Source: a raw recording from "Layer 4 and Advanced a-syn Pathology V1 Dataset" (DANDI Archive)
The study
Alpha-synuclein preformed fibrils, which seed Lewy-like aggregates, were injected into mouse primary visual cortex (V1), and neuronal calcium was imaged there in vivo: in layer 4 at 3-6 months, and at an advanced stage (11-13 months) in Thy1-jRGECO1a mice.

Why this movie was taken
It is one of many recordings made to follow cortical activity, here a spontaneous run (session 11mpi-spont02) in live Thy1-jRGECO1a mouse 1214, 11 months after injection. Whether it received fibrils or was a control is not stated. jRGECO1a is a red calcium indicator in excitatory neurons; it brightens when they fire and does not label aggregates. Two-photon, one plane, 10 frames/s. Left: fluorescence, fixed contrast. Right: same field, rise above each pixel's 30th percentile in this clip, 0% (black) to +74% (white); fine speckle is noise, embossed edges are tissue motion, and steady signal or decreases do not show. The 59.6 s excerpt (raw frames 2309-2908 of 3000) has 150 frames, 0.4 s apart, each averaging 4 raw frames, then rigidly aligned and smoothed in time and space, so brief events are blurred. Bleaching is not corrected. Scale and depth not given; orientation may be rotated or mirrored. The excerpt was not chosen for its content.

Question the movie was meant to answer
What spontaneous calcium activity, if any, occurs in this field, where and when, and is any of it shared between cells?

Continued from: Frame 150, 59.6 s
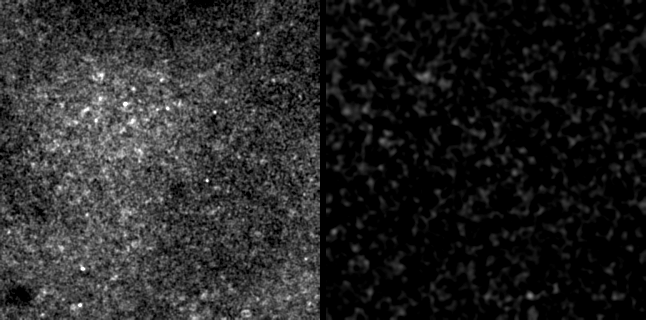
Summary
In this mouse visual cortex, spikes and synaptic input let calcium into excitatory neurons, jRGECO1a brightens, and clearance dims it. Second-long rises occur at well over a hundred sites, mostly on structures visible throughout, and many sites fire more than once. Somata, granules and vessels keep their contrast, and sideways movement stays within about half a pixel, so most changes are calcium.

The neuropil repeatedly rises by up to about 20% above its quietest level, across the whole field: at 0.0 s, 6.0-7.6 s, near 13 s, at 16.8-18.4 s, 24.8-25.6 s (the largest), 36.0 s, 40.4 s, 43.6 s, 50.4-52.0 s and, more weakly, 54.8 and 58.8 s. More cells are usually raised when it is high. Quiet spells separate these bouts, notably 10.0-11.2, 28.8-31.6 and 45.2-49.2 s, the last being longest. The quiet floor does not fall over the minute, so bleaching is not noticeable. The animal's treatment is unstated, so none of this can be attributed to alpha-synuclein.

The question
The movie answers most of it. Single-cell transients are clear: a touching pair at 0.0-1.6 s, two neighbours at 6.8-8.0 s, an upper-left profile near 18.8, 40.8 and 43.6 s, and lower-half cells at 36.0-37.2 s all brighten on a fixed outline and dim in place.

Activity is shared. About 24 sources are raised together at 0.4 s, 24 at 7.2 s and 30 at 25.2-25.6 s, more than independently timed transients would be expected to reach. The smaller groups at 36.0 and 43.6 s are within that limit taken alone, but coincide with neuropil rises. Sharing is partial: some cells fire in the lulls, and at 50.4 s the neuropil rises with hardly any cell. What drives the bouts is not recorded, common background may inflate coincidence slightly, and one plane cannot exclude a very small depth shift.

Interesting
1. The neighbouring pair is not always active together. Both fire at 6.8-8.0 s, but the larger is raised without its partner at 3.2 s, and the smaller without the larger at 0.0, 21.6 and 25.6 s. This suggests shared input on occasion rather than fixed coupling. Confidence is moderate, because there is only one joint event. Longer recordings would test it.

2. Some granules, such as one right of centre, stay bright from 0.0 to 59.6 s with almost no change. Lysosomal jRGECO1a, which does not respond to calcium (PMC4846379), or lipofuscin fits better than active dendrites. Persistence is sure, identity is not. Emission spectra and lysosomal staining would separate these.

3. Some groups may recur. At least six sites raised at 36.0-36.8 s, including a lower-right and a lower-edge cell, are raised again at 56.8-58.4 s, and seven from the opening 1.2 s return at 21.2-22.4 s, two to three times chance. Recurring ensembles are known in spontaneous V1 activity (PMC8376248). Confidence is low, with one repeat each among many comparisons. The full recording, with pupil and locomotion, would test it.

